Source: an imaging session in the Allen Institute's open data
# A motor cortex neuron that burst after it had been paid

One neuron in a mouse's motor cortex was wired to a water spout. When the neuron was active during a trial, the spout moved toward the mouth. The cell had burst strongly at rest, but for the first ten minutes of the task it did little. Then its large, long bursts returned, mostly after the water had arrived. Of its 30 largest calcium transients in the task, 28 fell in the pauses that followed a success. There they earned nothing and often held up the next trial.

The mouse never gained reliable control. The session instead shows a patch of cortex whose recorded cells responded most clearly in the seconds after a drink, and a conditioned neuron that began to do so partway through.

## The circuit and the task

Layer 2/3 of primary motor cortex is a recurrent network that combines sensory, frontal and thalamic input and drives the output neurons beneath it. In a five-month-old female mouse, 33 hand-picked cells were followed 125 micrometres deep, near the top of this layer, at 19 frames per second. They made the calcium indicator GCaMP6s under a Camk2a driver, so they are presumably excitatory. A transient, a brief rise in fluorescence, probably marks a burst of spikes. Sizes are given as percentages of baseline brightness, after removing the background glow, a signal shared by the quietest cells that probably comes from surrounding axons and dendrites. Inferred firing means the remaining signal with the indicator's slow decay taken out.

Nearly four minutes of rest preceded 93 trials lasting 24 minutes. A tone opened a ten-second window in which the conditioned neuron's fluorescence, when above a threshold, stepped the spout forward. Nine steps normally brought it within reach, and a lick released water. The next trial waited until the neuron had been quiet for half a second. Spout steps followed this cell's signal within about 0.1 seconds, and their number per trial tracked its activity (rank correlation 0.89) far better than that of any other cell.

The rig also scheduled about 2.5 seconds of blue light, starting 2.25 seconds after each reward or as a failed trial ended. The protocol calls this photostimulation, and the mouse had been injected with an unnamed virus, so the light was probably meant to act on neurons. Its delivery cannot be confirmed, and the animal's earlier training is unknown.

In other mice on this task, success typically improves within tens of trials, and the conditioned neuron grows more active in the last second before reward (Daie and colleagues, 2026, bioRxiv preprint). Everything measured below comes from one session in one mouse.

## The neuron would have earned more by resting

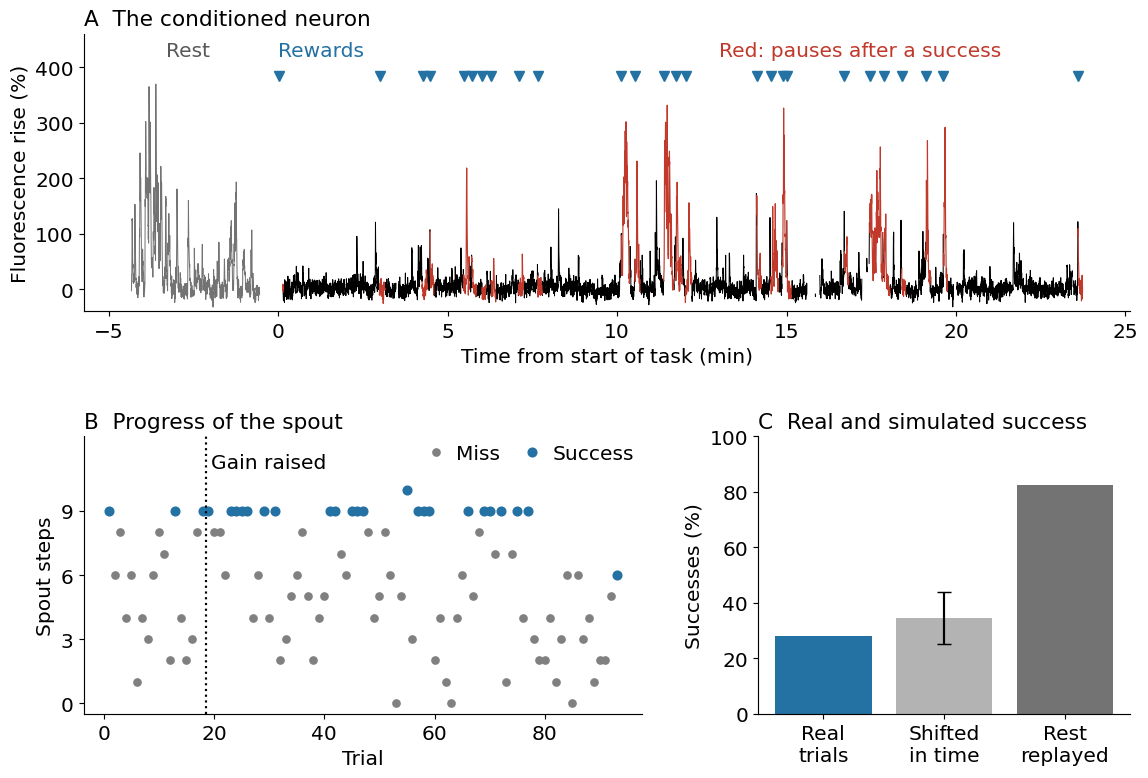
The mouse succeeded on 26 of 93 trials, or 28%. She won 3 of the first 18, after which the gain between fluorescence and spout speed was raised by about half. She then won 7 of 22, during which the threshold was raised slightly, and 15 of 37, before missing 15 in a row. She still drank promptly when the spout arrived on the final trial, so the collapse was not a simple refusal of water.

The conditioned neuron had been lively at rest, with 10 transients per minute, including its largest of the session. Inside the trial windows it produced 3.2 per minute. A simple model of the spout, which predicted 76 of 86 held-out trial outcomes, gives a sense of the cost. Fed the resting activity, it succeeds on 83% of trials, or 75% using only the quieter second half of the rest. Fed task activity from randomly shifted windows, it succeeds on 34% (95% range 25 to 44%). Requiring a quiet start, as in real trials, barely changes the resting figure and lowers the shifted one to 28%. The real trials did no better than windows placed without regard to the tone.

The cell may have been chosen during an unusually active spell. Whatever inputs drove it at rest were probably weak while the mouse waited for the spout.

## Much of the feedback did not come from the neuron

The threshold at first lay only about 1.3 standard deviations above the cell's quiet signal, so 10% of quiet frames crossed it. After it was raised, 3 to 4% still did. Of 494 spout steps in trials with intact imaging, 58% came when the neuron showed no clear activity, or a third if even the faintest rises count as activity. In the 40 trials with no clear activity at all, the spout still advanced a median of four of the nine steps. Measurement noise and background glow, perhaps with some spikes too small to see, carried it almost halfway.

The neuron usually decided the outcome nonetheless. It produced a transient in 21 of 24 successes and in only 16 of 62 misses. The three successes without one all came between trials 25 and 29, when the gain was high and the threshold still low. A circuit can only discover which cell matters if the spout's movement tells it something about that cell. It is a reasonable guess, untested here, that this diluted feedback hindered learning.

## A late burst appeared midway through the session

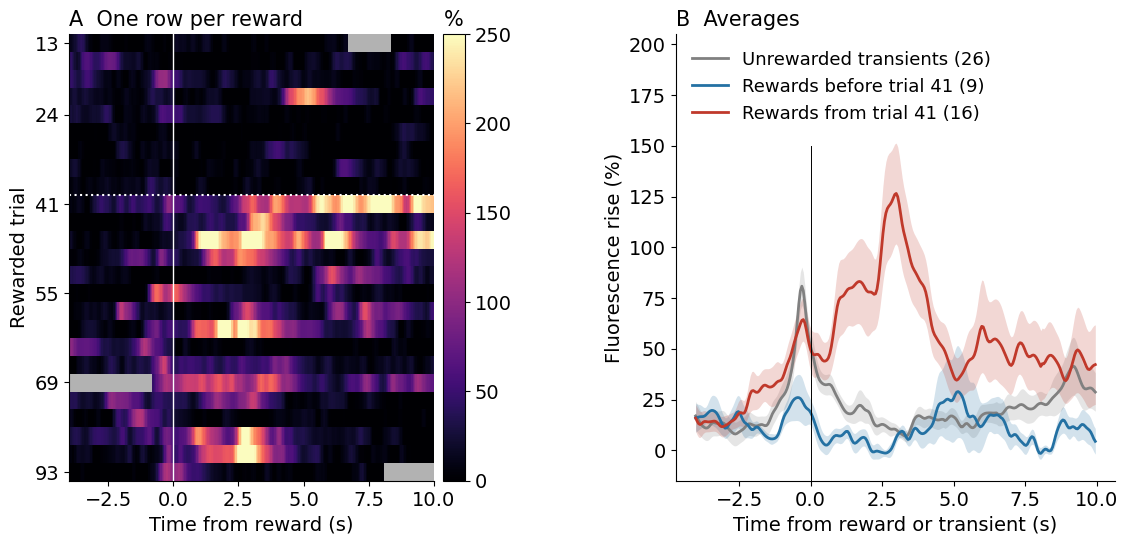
The figure shows the conditioned neuron around each reward except the first, which was followed by an imaging gap. Grey patches are lost images, and shaded bands are standard errors. After the nine rewards before trial 41, the cell averaged 9% above baseline between two and five seconds after the water. After the 16 rewards from trial 41 onward, it averaged 85%. Its fluorescence more than doubled after 10 of these 16 rewards, against 1 of the earlier 9. The dividing trial was chosen by eye, but the change narrowly survives a shuffle that allows for that choice (p = 0.04).

This was new firing, not a fading indicator. The average signal reached 64% just before reward and sagged as drinking began, when inferred firing halved. It then climbed in two stages, to about 80% during drinking and to 127% at three seconds. The second climb began just as the light was due and licking stopped.

Nor did the cell simply tend to burst twice. In the same part of the session, 26 transients far from any reward were followed by only 13% in the matching window (p = 0.001 against rewards). Misses were followed by 8%. Background glow did not grow after the later rewards, and the cell's baseline drifted by only a few percent. Sideways brain motion after reward was typically half a micrometre. The lick bouts were unchanged too, lasting a median of 2.3 seconds early and 2.4 seconds late.

The bursts carried a price. Because a new trial required a quiet neuron, the extra wait after a success grew from an average of 0.7 seconds to 3.2 seconds, mostly through a few long waits of up to 16 seconds. This rule also stretches the pauses around the cell's activity, which flatters the count of 28 large transients in 30. Those 28 were clustered in 12 pauses. The fixed window from two to five seconds is free of that bias.

Some change did occur at the useful time. Activity in the two seconds before reward rose from 15% to 44%, though the raised threshold demanded more of later successes. Counting successes and misses alike, the cell produced a transient in 13 of 38 well-imaged trials before trial 41, in 21 of 33 from there to trial 77, and in only 3 of the last 15. This could be learning that did not last, or a passing spell of excitability.

Daie and colleagues also saw more activity after reward, and longer pauses, and attributed this to activity lingering from late in the trial. In this cell the late activity had a peak of its own, twice the height of the one that earned the water. One possible mechanism is misplaced credit. Reward may strengthen whichever inputs are active near it in time, including those that fire during and after drinking. Another is that the mouse adopted a new movement which happens to drive this cell. The light may also have contributed, although the first climb preceded it. The cell's strong bursts at rest show that it needed no new synapses to fire this hard.

## The neighbours responded as drinking ended

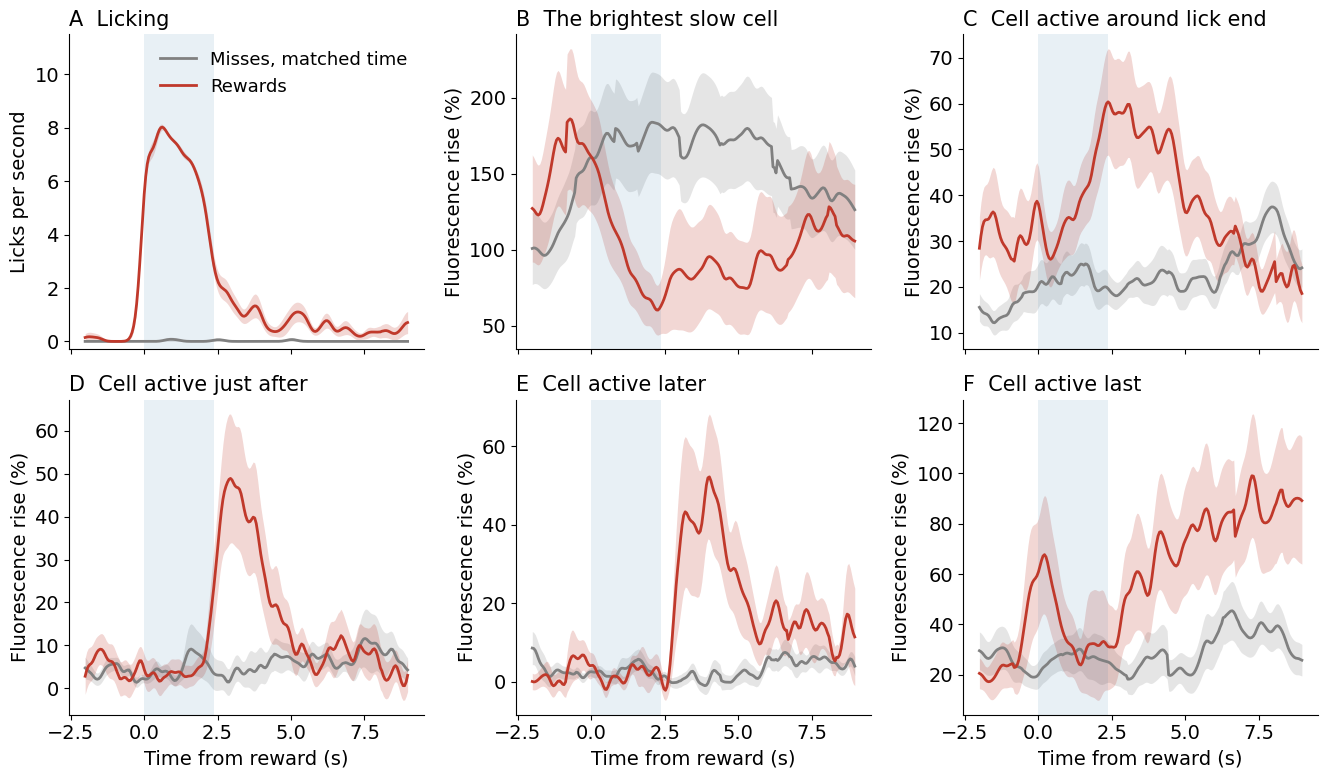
Other cells were already firing after the early rewards. On each success the mouse licked about seven times per second for a median of 2.4 seconds, shaded blue in the figure. During this bout, no cell other than the conditioned neuron reliably increased its firing, and two normally busy cells were suppressed. One (panel B) fell to a fifth or less of its usual inferred firing and the other to essentially nothing.

Then, two to five seconds after reward, six of the 33 cells fired above chance, allowing for the number of cells tested. They included the conditioned neuron. Five reached 2.3 to 6.7 times their session average, and the sixth owed its place to just three transients. A seventh cell rose 2.6-fold at five to eight seconds.

The four neighbours in panels C to F reached their peak inferred firing at about 2.1, 2.6, 3.0 and 6.9 seconds, but the order of the first three was not stable. These were also chancy responses. The cell in panel D produced a transient after 13 of 25 rewards and 4 of 66 misses. The cell in panel E did so after 10 rewards and 4 misses.

Unlike the conditioned neuron, these two responded equally in both parts of the session: 31% then 30% for one, and 31% then 28% for the other. Only one other cell, a slowly fluctuating one with no reliable reward response, rose by as much as the conditioned neuron. From one reward to the next, the conditioned neuron's burst did not track its neighbours' responses, so they may share no more than timing.

What sets off the late activity is uncertain, because the scheduled light began almost exactly when licking usually stopped. Light alone is not enough, since the same period followed every miss and the six cells then stayed below their average (the grey traces are matched for light timing). But light combined with reward, or a light that interrupts drinking, cannot be separated from the end of licking itself.

Reward responses are known in motor cortex. In a simple conditioning task, pyramidal cells responded to a novel reward and then habituated (Lee and colleagues, 2022, eLife). The delay seen here argues against these cells responding directly to the arrival of water. My guess is that they accompany what the mouse does next, such as swallowing, shifting her paws or grooming.

## Two groups of cells leaned in opposite directions

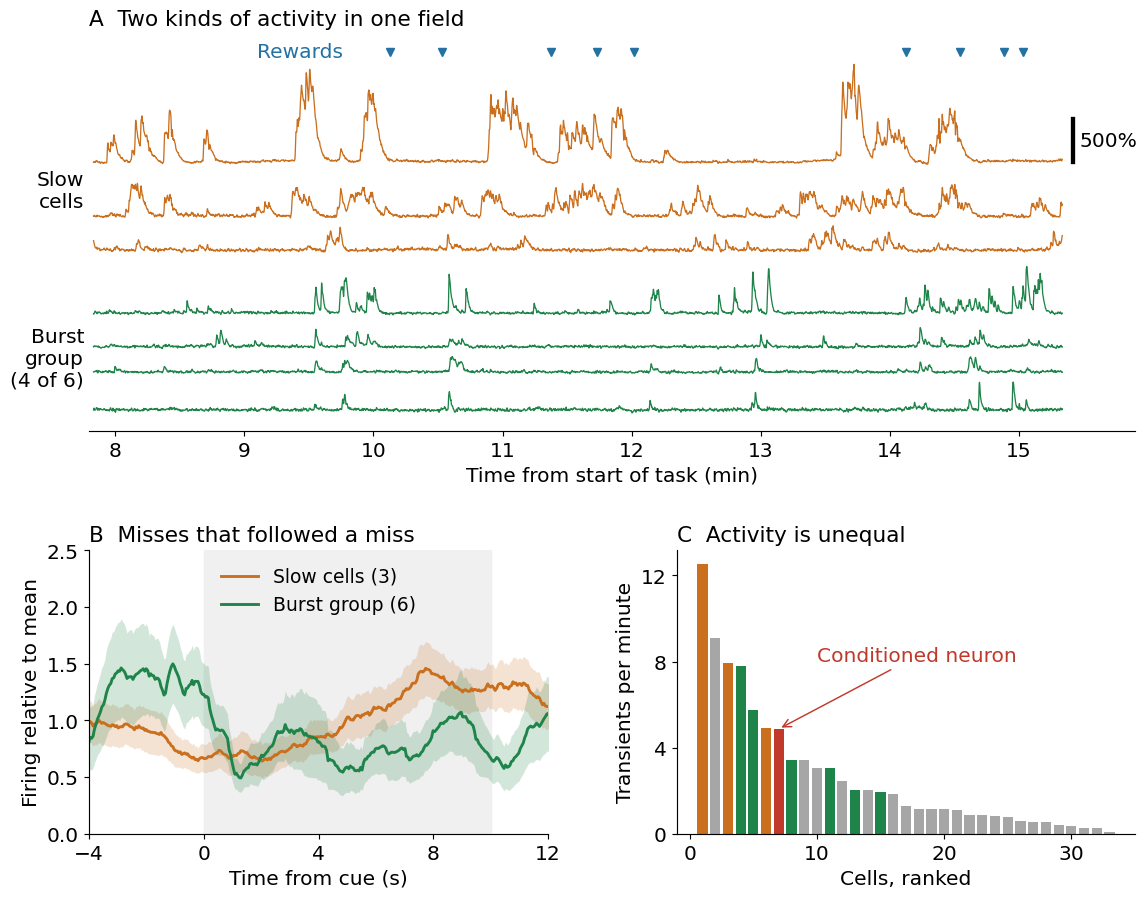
Most pairs of cells shared little beyond the glow, whose removal took the median correlation from 0.18 to zero. Two small groups stood out. Six cells, here called the burst group, fired brief transients together, with an average pairwise correlation of 0.31 in the task and 0.26 at rest. Three slow cells were active in drawn-out spells. The two most prominent correlated at 0.34 in the task and 0.64 at rest, while the third was only loosely attached. No two traces shared their frame-to-frame noise, so none of this reflects one cell measured twice.

The groups were opposed, weakly during the task (correlation −0.14) and more clearly at rest (−0.39), and remained so with the glow left in. The burst group rose with the glow (0.43) and, weakly, with small sideways brain movements (0.17). The slow cells tended to fall as the glow rose.

The burst group includes the last two cells of the previous figure, so part of the activity after reward belongs to a pattern also present at rest. The group's inferred firing dropped to 0.3 times its average during drinking, then reached 2.6 times at two to five seconds.

Both groups also followed the trial cycle without water. Across 46 misses that followed another miss, the burst group's inferred firing fell from 1.3 times its average in the four seconds before the tone, which include the end of the scheduled light, to 0.7 times shortly after (p = 0.01). The two prominent slow cells climbed from 0.7 times their average in the first three seconds to about 1.4 times in the last four.

A plausible reading is that the burst group follows fidgeting and the slow cells follow stillness, with the mouse settling as she waits. Movement is known to excite some motor cortex neurons and suppress others, at least in layer 5B (Schiemann and colleagues, 2015, Cell Reports). Without a record of body movement or pupil size, this remains an interpretation.

The pattern of correlations across all pairs carried over from rest to task (0.60), suggesting stable wiring or stable shared input. The conditioned neuron belonged to neither group, correlating near zero with both. Switching between these two states would therefore have moved the spout only through the glow.

## One cell dwarfed the rest

Activity was very unequal. Among about 2,000 transients in the task, the median cell produced 1.3 per minute. About a third of the cells produced fewer than one per minute, and the busiest seven supplied 60% of the total. Cells kept their rank between rest and task (0.84). Since they were picked by hand, the layer as a whole is probably sparser still.

The brightest slow cell was in a class of its own. A typical cell's transient peaked at 75% above baseline. This cell's peaked at about 540%, and its largest exceeded 1,100%. It had 35 bouts with a median length of 11 seconds, and one ran for 50 seconds. Its signal took 1.7 seconds to halve, against about 0.8 seconds in most cells. It stayed above twice its baseline for 73% of the rest period and 31% of the task, but was nearly silent for the task's first 200 and last 90 seconds.

It may even have blinded the microscope. The image went dark nine times. Eight of these blackouts, in four clusters, began while this cell was in the top 3% of its brightness range, as expected if it tripped the detector's overload protection. The other coincided with the first scheduled light. The rig's estimate of focal depth also followed this cell, so brain movement in depth could not be checked.

Its repeated sharp rises and smooth decays, its partnership with another cell and its suppression during drinking all point to a living neuron under network control. Sustained high-rate firing that piles up calcium is the probable cause. Unusually heavy indicator expression or poor calcium clearance could contribute.

## The start of a trial reached the field but few cells

The start of a trial, when the tone sounded and the spout withdrew, raised the background glow by about 4%, peaking near 0.4 seconds. The rise was still 3% on trials that had not been delayed by the wait for quiet. Two of the 33 cells rose briefly beyond the glow, allowing for the number tested, but only by about 5% and 10%. The larger response came from the cell that also fired as licking ended. The conditioned neuron showed no reliable response.

The glow rose about twice as much around reward. It built up as the spout approached and peaked 9 to 10% above its average within 0.2 seconds of the water, seconds ahead of the late-firing cells. Part of that build-up is expected, since the glow itself helped to push the spout. Incoming axons or unrecorded neurons probably carried these prompt signals.

The end of a failed trial dimmed the glow by about 3% for a second or so. That dip began with the scheduled light, which may have caused it. No cell carried a clear failure signal to match the activity after success.

Taken together, these observations suggest why the task may have been hard for this circuit. The chosen neuron had no evident drive from the tone, stood apart from the two main patterns of local activity, and controlled a spout that often moved without it. The one strong event it became tied to was the aftermath of reward, which could only occur once the trial had already been won.

